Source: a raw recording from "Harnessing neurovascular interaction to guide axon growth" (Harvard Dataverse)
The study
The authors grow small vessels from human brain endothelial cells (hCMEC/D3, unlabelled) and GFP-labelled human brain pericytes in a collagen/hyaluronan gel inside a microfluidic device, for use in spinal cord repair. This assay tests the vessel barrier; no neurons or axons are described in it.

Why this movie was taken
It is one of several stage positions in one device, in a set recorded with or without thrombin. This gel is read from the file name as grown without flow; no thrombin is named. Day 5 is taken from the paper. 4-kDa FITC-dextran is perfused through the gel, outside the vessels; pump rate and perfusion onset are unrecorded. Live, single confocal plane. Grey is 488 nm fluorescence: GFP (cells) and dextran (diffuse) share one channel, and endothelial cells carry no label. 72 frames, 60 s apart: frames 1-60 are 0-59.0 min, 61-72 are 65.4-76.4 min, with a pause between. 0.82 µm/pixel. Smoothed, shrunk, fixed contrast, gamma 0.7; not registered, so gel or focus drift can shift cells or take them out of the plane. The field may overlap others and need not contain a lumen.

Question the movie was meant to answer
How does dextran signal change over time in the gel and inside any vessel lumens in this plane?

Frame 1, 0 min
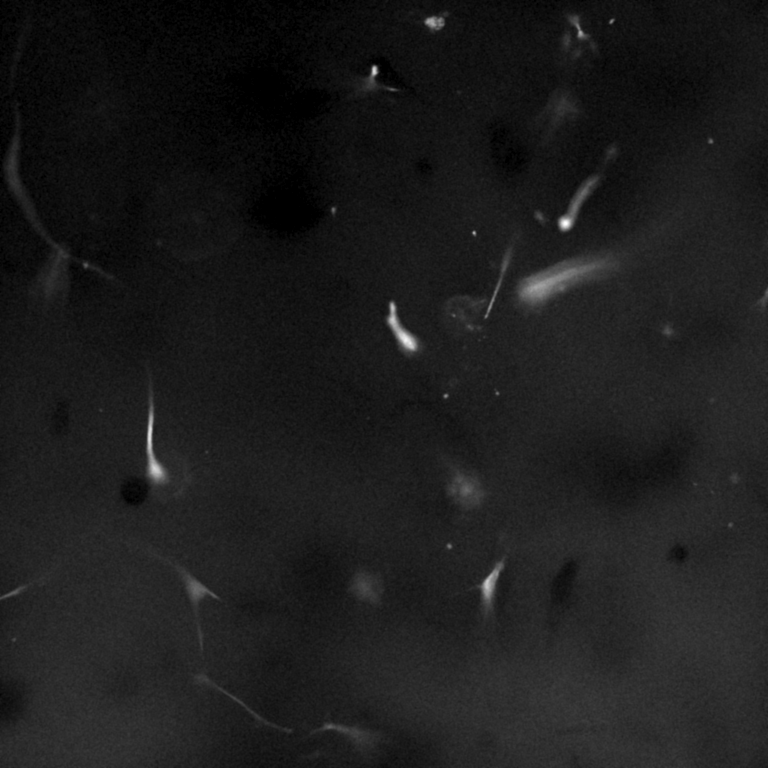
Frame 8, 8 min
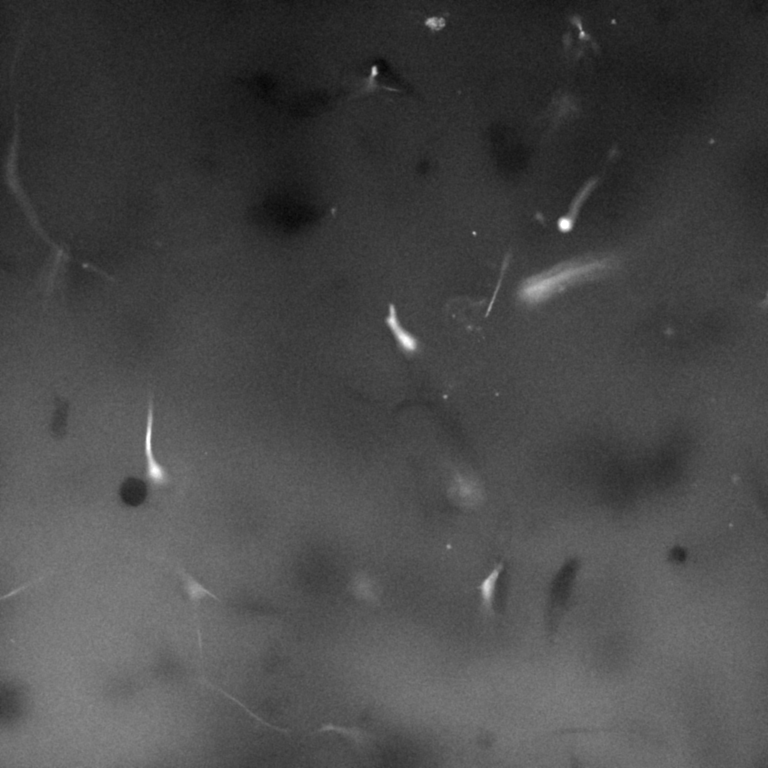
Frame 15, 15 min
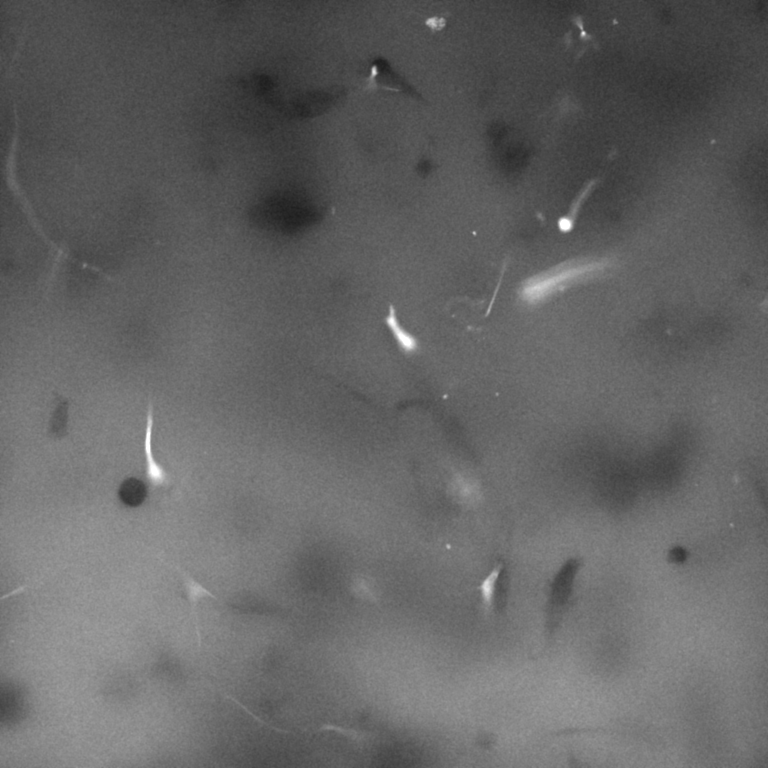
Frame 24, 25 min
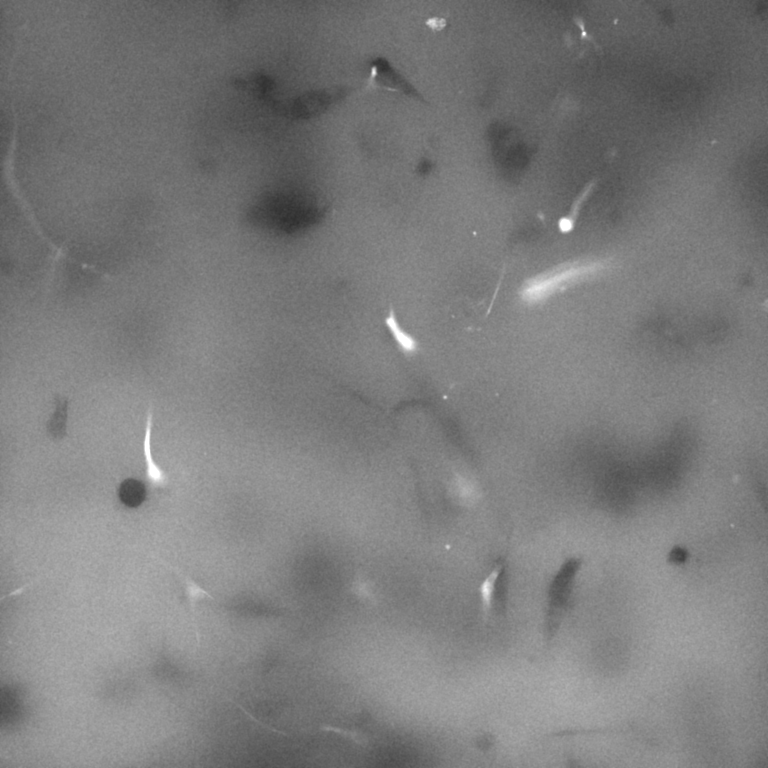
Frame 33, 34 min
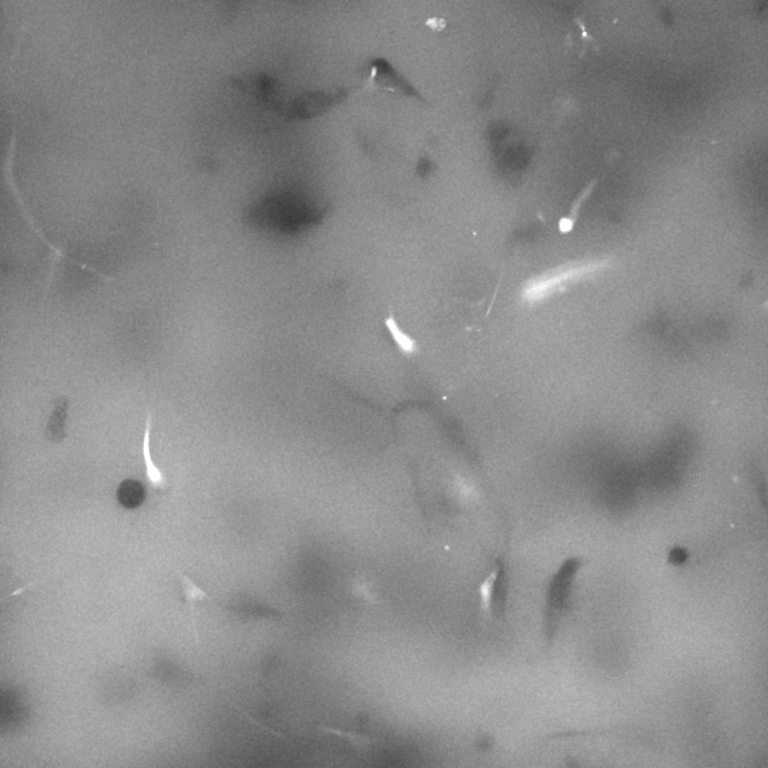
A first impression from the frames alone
A pericyte process shortens steadily while its remaining stalk thickens, leaving a dark thread along its former path. Seen: the GFP process becomes shorter throughout the movie. The cell changes from a thin long stalk on a small body to a short, thick, bright teardrop. From about 41 min a faint dark thread continues in line with the tip, along the path the GFP once occupied. Inference: shortening with thickening is what cytoplasm drawn back toward the body would give, leaving a GFP-poor retraction fibre that displaces dextran. Simple loss of focus should not thicken the stalk. Some loss continues after dextran has levelled off, so haze cannot explain all of it. Caveats: dextran haze and fixed contrast can make a saturated stalk look wider, and an oblique process leaving a drifting plane can look shorter. The thread could also be collagen bundled along the old path.

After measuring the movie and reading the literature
Pericyte arm seems to shrink; probably focus drift
In one cell, a glowing arm of a vessel-supporting cell seems to shrink by about 30 micrometres in 76 minutes and leave a faint dark line, but it does not thicken, and slow focus drift explains the picture better than the cell pulling its arm in.

First, what is missing: the test that would separate a cell pulling in its arm from an arm leaving the focal plane is a z-stack or membrane dye, and there is none. The cause is therefore untested, and the finding rests on one cell.

What is seen: this pericyte's GFP process recedes about 39 px (32 µm) in 76 min relative to the neighbouring dark disk. Rising dextran hides the faintest tail but not the rest, since GFP at one point on the stalk falls almost to zero late while background rises about 7%. All 7 of 7 stalk segments end darker than the surroundings, forming a thread on the old path.

The claimed thickening is not there. At equal contrast, and equal distance from the base, the stalk keeps its width and then narrows, apart from a small transient rise. The fat teardrop on the display comes from haze and clipping. Total GFP is roughly constant over the first 11 frames, with a shift towards the body, but is unmeasurable later.

Focus changes during the movie. The cell body's own lower edge sharpens about twofold as the stalk disappears, although displaced dextran could contribute. Elsewhere in the field one GFP process gains contrast in 13 of 14 segments, and an unlabelled dark thread emerges with no GFP process withdrawing along it. In the three fields of this device, 10 of 14 traced processes lose GFP along most of their length, 2 gain and 2 are mixed or persist. The full pattern, with dark contrast along most of the arm, recurs in only one other arm (field02) and in neither of 2 traces from another device.

Results against drift: dimming stalks do not generally broaden (1 of 6 segments here, 8 of 48 elsewhere); the disk edge is stable to frame 35; the upper thread stays near focus; and a bright cylinder cannot turn dark merely by defocus, so the thread is either an emptied process or a separate one beside it (inference). It was already dark beyond the bright stalk by frames 13-16, which allows a pre-existing endothelial or collagen track.

Single-plane imaging, fixed contrast and lack of registration could have produced the apparent shortening and did produce the apparent thickening. I favour drift plus dextran contrast (about 60%) over retraction (about 30%). The source paper, as far as read, does not discuss it. Retraction of cultured brain pericyte processes is already known (PMC10693527); only a persistent GFP-poor fibre would be new, and that is not shown.

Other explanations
1. True process retraction leaving a GFP-poor, dextran-excluding fibre: about 30%. For: steady front, collinear dark thread in 7 of 7 segments, early distal loss (about 7 units) with body gain (about 14), and no general broadening. Against: no thickening at matched contrast, the body sharpening into focus, and other GFP in the same field gaining contrast. The early body gain also fits the body coming into focus.
2. Dextran contrast inversion of an unchanged cell: about 3% as sole cause. Explains the dim far tail only.
3. Photobleaching: about 2%. Predicts proportional loss, not an advancing front, and no gains.
4. Cell injury, severing or imaging/perfusion stress: about 5%; no fragmentation seen, not testable.
Thread identity (separate, untested): a pre-existing unlabelled endothelial process or collagen track is at least as likely as a retraction fibre, since it is dark beyond the bright stalk by f13-16.

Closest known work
Nearest opened: PMC10693527 (passages read). Cultured human brain vascular pericytes extend and contract processes, and retract them after noradrenaline. Same: pericyte type, minute-scale imaging. Differs: 2D, label-free DIC, no dextran, no dark thread.
PMC6057109 (passages read): brain pericytes in vivo show slight extensions and retractions of terminal processes, over days. Differs: time scale and setting.
PMC11081009 and PMC9786993 (search openings only): retraction fibres left by migrating cells or protrusions. Differs: not pericytes in a dextran-filled gel.
PMC10902105 and PMC8341626 (search openings only): shadow or negative-contrast imaging, which is how the thread is seen here.
Left as new: only a persistent GFP-poor fibre on a withdrawn pericyte process in a 3D gel, which this movie does not establish.

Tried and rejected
- First landmark registration and disk measurement used wrong coordinates; replaced by a check.
- Traces in a check for lowL, f02 and f05 were offset by the sheet title height; redone in checks. The 'line' and upL traces were placed correctly.
- Late total GFP rejected as evidence because of clipping.
- Broadening as proof of defocus: rejected after counting (1 of 6 and 8 of 48 segments).
- Gaussian fits in late frames that wandered to the flanks were not used.
- A check uses fixed lines with limited lateral search, so drift along or away from a line can mimic fading or gain; its counts are approximate.
- Thrombin and high-hyaluronan movies were not opened; they are not matched controls.

